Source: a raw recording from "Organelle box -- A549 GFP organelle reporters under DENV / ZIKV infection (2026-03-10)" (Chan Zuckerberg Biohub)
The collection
Live A549 human lung adenocarcinoma cells, each well carrying one GFP-tagged organelle marker, are imaged in 3D every 6 hours on a spinning-disk confocal, in two uninfected wells, a dengue-infected well and a Zika-infected well. It lets organelles and cell shape be compared across these conditions.

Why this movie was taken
It is one of 16 dengue fields with this marker, all from well C3, not chosen for what it shows; fields of one well may overlap and are not independent replicates. Left: GFP-tagged ACTB, marking the actin cytoskeleton, as a maximum projection that may miss part of the cells' depth (gamma 0.7; the brightest parts can saturate). Right: label-free phase reconstructed from brightfield, one plane. Four frames, at 0, 6, 12 and 18 h after the first; 0.353 µm per pixel. Filming began a few hours after virus was added; the dose is not given. No channel reports which cells are infected. Cells can move, divide or detach unseen between frames. Bleaching, drift and focus are uncorrected.

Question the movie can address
What, if anything, changes in the actin reporter, cell shape and cell number over 18 h in a dengue-exposed well, and does it differ from uninfected and Zika fields?

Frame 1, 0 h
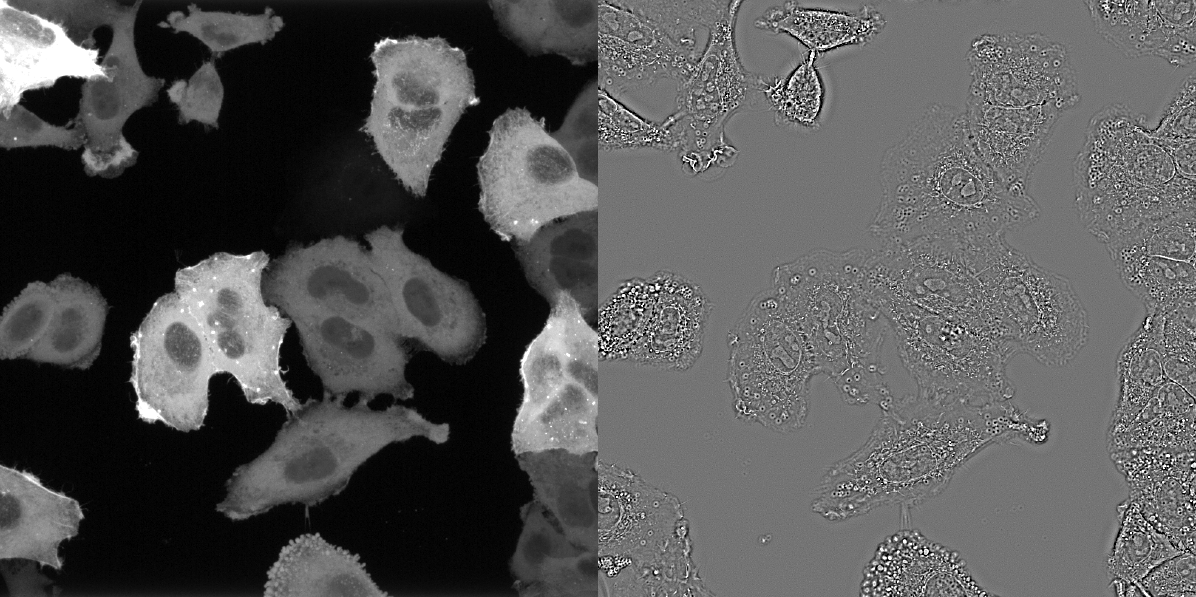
These are A549 cells, lung-derived epithelial cancer cells that attach, crawl and divide as loose islands. Their β-actin cycles between soluble monomers and filaments: branched networks push the edge forward, bundles fill spikes and retraction fibres, and the myosin-loaded cortex holds shape. GFP-ACTB labels both pools, so total brightness mostly reports expression, while edges, spikes and puncta say more about assembly.

A few hours after exposure, the culture is subconfluent and mostly well spread. Much of the reporter is diffuse in the cytoplasm, with darker nuclei and few obvious stress fibres, suggesting a large soluble pool, although projection can hide thin bundles. Filament-rich actin probably accounts for the bright rims, fine marginal spikes and scattered puncta. Thin bridges still tie the central island to the elongated cell below it, consistent with retraction fibres or residual contacts. Expression varies widely: phase shows a broad, flat cell above the island that is almost reporter-negative. Two small, thick, narrow cells of matching reporter level are joined by a thin bridge, so they are probably daughters that have just divided and not yet respread. Some strongly granular cells also differ from their neighbours.

In other work, dengue enters by endocytosis, replicates on ER membranes and usually releases progeny many hours later. Any cytoskeletal effect may therefore still lie ahead; nothing here identifies infected cells, and this variety could be normal.

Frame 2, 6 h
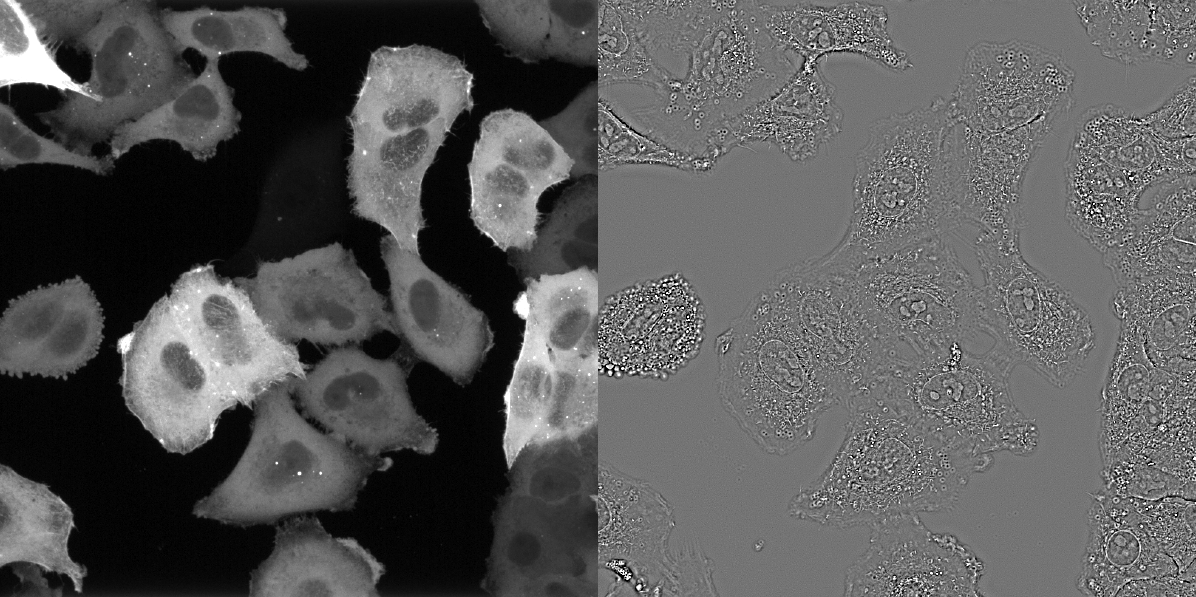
The cells are remodelling their edges and contacts, much as motile A549 cells would, with no sign of collapse. The three dimmer cells of the central island have pulled partly apart. Gaps now separate them, crossed by fine spikes and thin strips, which suggests that cortical contraction and crawling outpaced adhesion. The right-hand cell has stretched until its tip meets the tapered tail of the bright pair above, two cells divided by a clear seam in phase. The cell below the island has lost its long extension and become triangular.

The two small, narrow cells have spread while still joined by their thin bridge, as daughters do when they leave mitosis. The lowest cell has traded its knobbly margin for a smoother one with less granularity, so neither feature was evidence of decline. The far-left pair stays granular and has lost its last thin lamella, so its whole visible margin is now scalloped. Short strands over the nuclei of the bright pair, already present at 0 h, probably mark dorsal ridges or microvilli. A bright cell in the group near the field margin, which showed one nucleus, now shows two side by side; it has probably divided, or an equally bright neighbour has moved in.

No tracked central cell is lost, and the reporter stays largely diffuse. Six hours between frames hides the steps, and none of this is specific to dengue.

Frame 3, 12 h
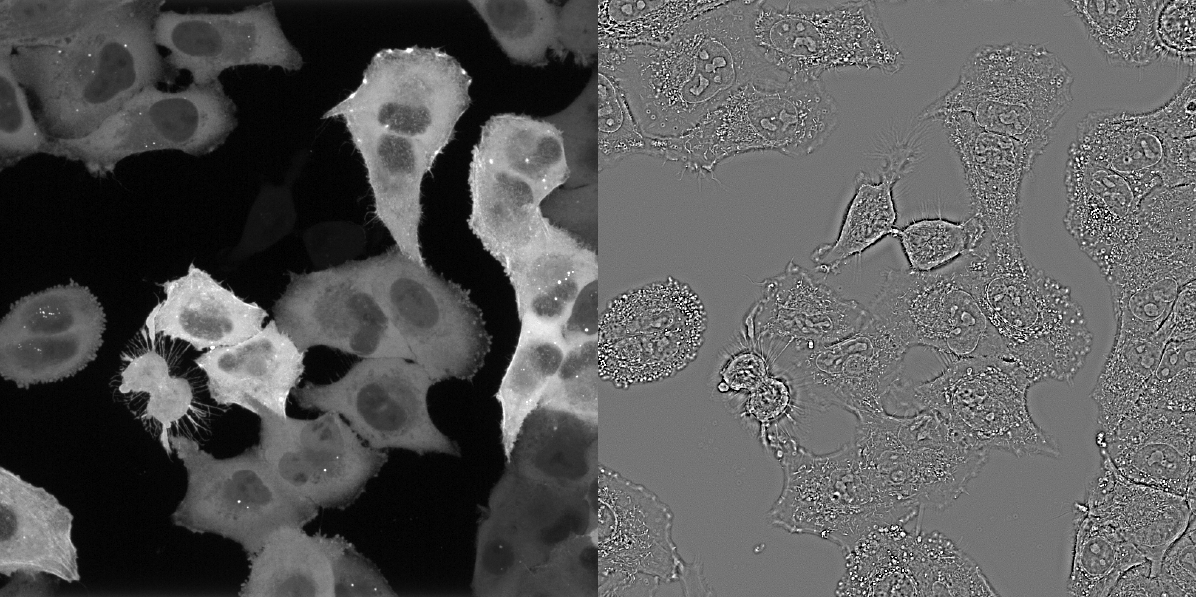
The culture is proliferating, and its actin has been reorganised for division. One cell of the bright pair at the island's left edge has rounded and pinched in two. Its late-cytokinesis daughters are ringed by spiky retraction fibres, probably membrane tethers holding them to their former footprint while cortical actomyosin rounds and cleaves them. Beside them lie two small, spread bright cells, probably daughters of the other bright cell, which would have divided earlier. The nearly reporter-negative cell has also become two compact cells joined by a thin bridge, so low GFP-ACTB did not prevent division. Two nuclei now lie where the triangular cell was, suggesting another division, although a neighbour could have moved in. A further rounded cell with spikes, cut by the field margin, is probably in mitosis.

The gaps within the island were partly reversible: the two upper dim cells now abut along a fine seam. The bright pair above has spread as a unit into a fan-shaped front with edge puncta and a tapering tail. In the spread cell at the lower-left margin, parallel actin bundles now converge on one corner, a local gain in stress-fibre-like structure.

These dividing cells show no cell-cycle arrest, but whether they are infected is unknown. The brightest cell, at the upper-left margin, is gone; it was already retreating across the field edge at 6 h, so it has probably crawled out of view.

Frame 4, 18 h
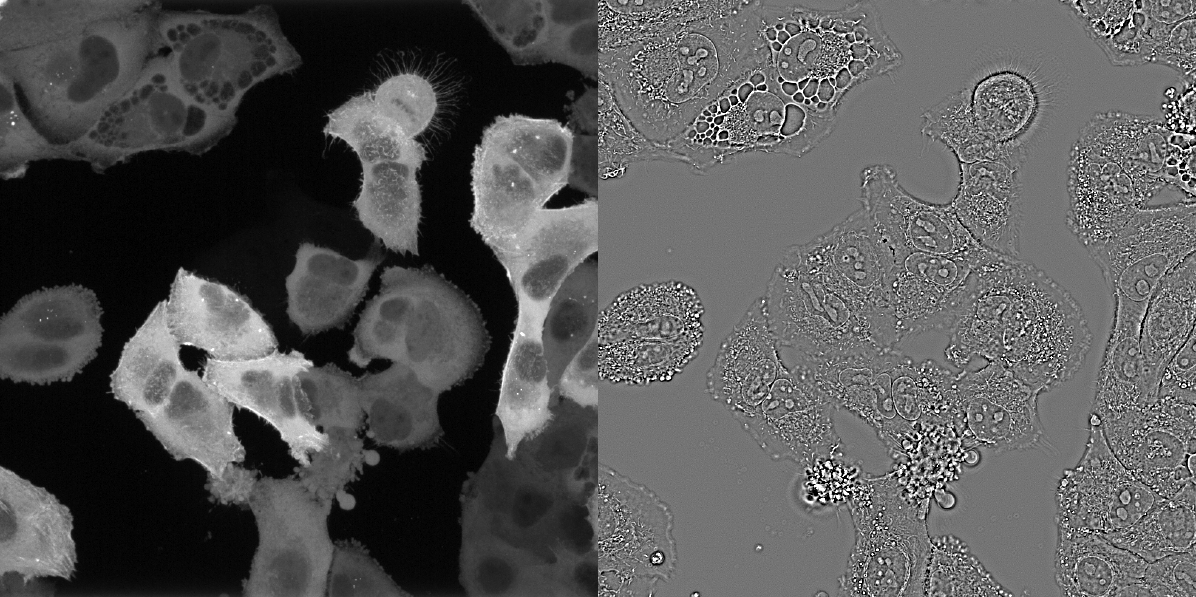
Two severe changes now appear beside continuing division: swelling of internal compartments and cell death. The two linked cells that were small, narrow and bridged at 0 h, then spread normally through 12 h, have filled with large, smooth-edged vacuoles, mostly a few micrometres and at most about 10 µm across, packed around their nuclei. These exclude GFP-ACTB without an obvious actin coat, consistent with fluid-filled compartments, perhaps endolysosomal or ER-derived. They are not alone: cells cut by the opposite field margin also hold clusters of such vacuoles. At the island's lower edge two bodies have shrunk into granular, blebbing masses. They probably come from the dim cells there at 12 h, although one dim cell with an intact nucleus still lies beside them. A third such body sits at the field margin beside vacuolated cells. Blebs form where contractile cortex tears from the membrane; diffuse reporter inside them suggests they still retain cytosol. Apoptosis is likely but unproven.

Elsewhere, the spiky daughters have respread, and the nearly reporter-negative cells have flattened into the gap beside the island, whose two upper dim cells have separated again. A cell in the upper bright group has rounded on retraction fibres; a dark bar across it, which the reporter avoids, fits a metaphase plate. Two interphase nuclei remain beside it, so the former pair is now three cells, by an uncaptured division or a new arrival.

Zika can drive ER-derived vacuolation and paraptosis-like death [PMC6971992], whereas dengue killed only a minority of A549 cells by 48 h in one study [PMC3817122]. Infection status is needed to implicate dengue here.

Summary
A549 cells attach, crawl and divide by cycling β-actin between a soluble pool and filaments in the cortex, leading edge and spikes. At 0 h GFP-ACTB was largely diffuse, with brighter rims, spikes and puncta. By 6 h the central island had loosened into spike-bridged gaps, and two small bridged cells, probably new daughters, had spread. By 12 h some contacts had re-formed. One bright cell was in late cytokinesis on retraction fibres, its neighbour had probably divided, and the nearly reporter-negative cell had become two linked cells.

By 18 h these daughters had respread, and another cell had rounded on retraction fibres, with a dark bar that fits a metaphase plate. In the same interval the bridged pair of 0 h filled with large vacuoles around their nuclei, as did other cells at the opposite field margin. Two bodies at the island's lower edge, probably from the dim cells there at 12 h, and one at the margin became granular and blebbing, consistent with death. Adhesion, motility and division therefore continued in most cells while several deteriorated abruptly.

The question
Partly. Actin and shape changed mostly through ordinary edge remodelling (0 to 6 h) and division (12 and 18 h), with no field-wide collapse; stress-fibre-like bundles became clearer in one marginal cell. Conspicuous vacuolation and blebbing death appear at 18 h. Cells covered about 58% of the field at 0 h and 69% at 12 and 18 h, but spreading, probable death and traffic across the edges prevent a reliable net count. Reporter brightness is no guide to actin content, because expression varies between cells and bleaching is uncorrected.

Comparison with two uninfected fields (one per well), two Zika fields and one more dengue field gives a tentative difference. Mitotic rounding on retraction fibres occurs in the uninfected wells too, so that actin change is ordinary division. No comparable vacuole-packed cells were found in the uninfected fields; both Zika fields held vacuolated cells by 18 h, while the second dengue field had shrunken, blebbing bodies but no clear vacuolation. The share of cell area with coarse phase texture, which rises where vacuoles and dying cells are seen, went from 6 to 18 h from 14 to 32% here, 14 to 23% in the other dengue field, and 12–16 to 24–29% in Zika; in the uninfected fields it went from 8 to 6% and from 12 to 13%. This texture also responds to rounding and focus. A granular, blebby cell persisted for hours in one uninfected field, so granularity or blebbing alone is not diagnostic. With one well per virus and infected cells unmarked, a well effect or background stress cannot be excluded.

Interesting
1. The two most vacuolated cells are probably sisters: they were joined by a thin bridge at 0 h, matched in reporter level, and vacuolated in the same interval while an adjoining cell stayed largely clear. Infection before or around their division, or another inherited state, could synchronise them. But vacuoles also appeared in cells at the opposite margin, so kinship is not required. Confidence is moderate for kinship and low for cause. Dengue NS3 or dsRNA staining with LAMP1 and ER markers, alongside uninfected wells, would test this.

2. The far-left body stayed compact, granular and scalloped without migrating or visibly dividing. At 0 h a notch and a bright rim separated its two nuclei, so it is more likely two tightly apposed cells than one binucleate cell. An uninfected field holds a similar round, granular, two-nucleus body that also persisted for 18 h, so this state does not need virus. Whether it is senescent is unknown. A membrane dye, a FUCCI cell-cycle reporter and a senescence assay would help.

3. The adjacent bright cells probably divided within hours of each other, and their presumed daughters stayed bright. They may be sisters inheriting both cell-cycle timing and reporter level. Confidence is moderate for inherited expression and low for kinship. Lineage tracking every 10 minutes, begun a generation earlier, would test both.

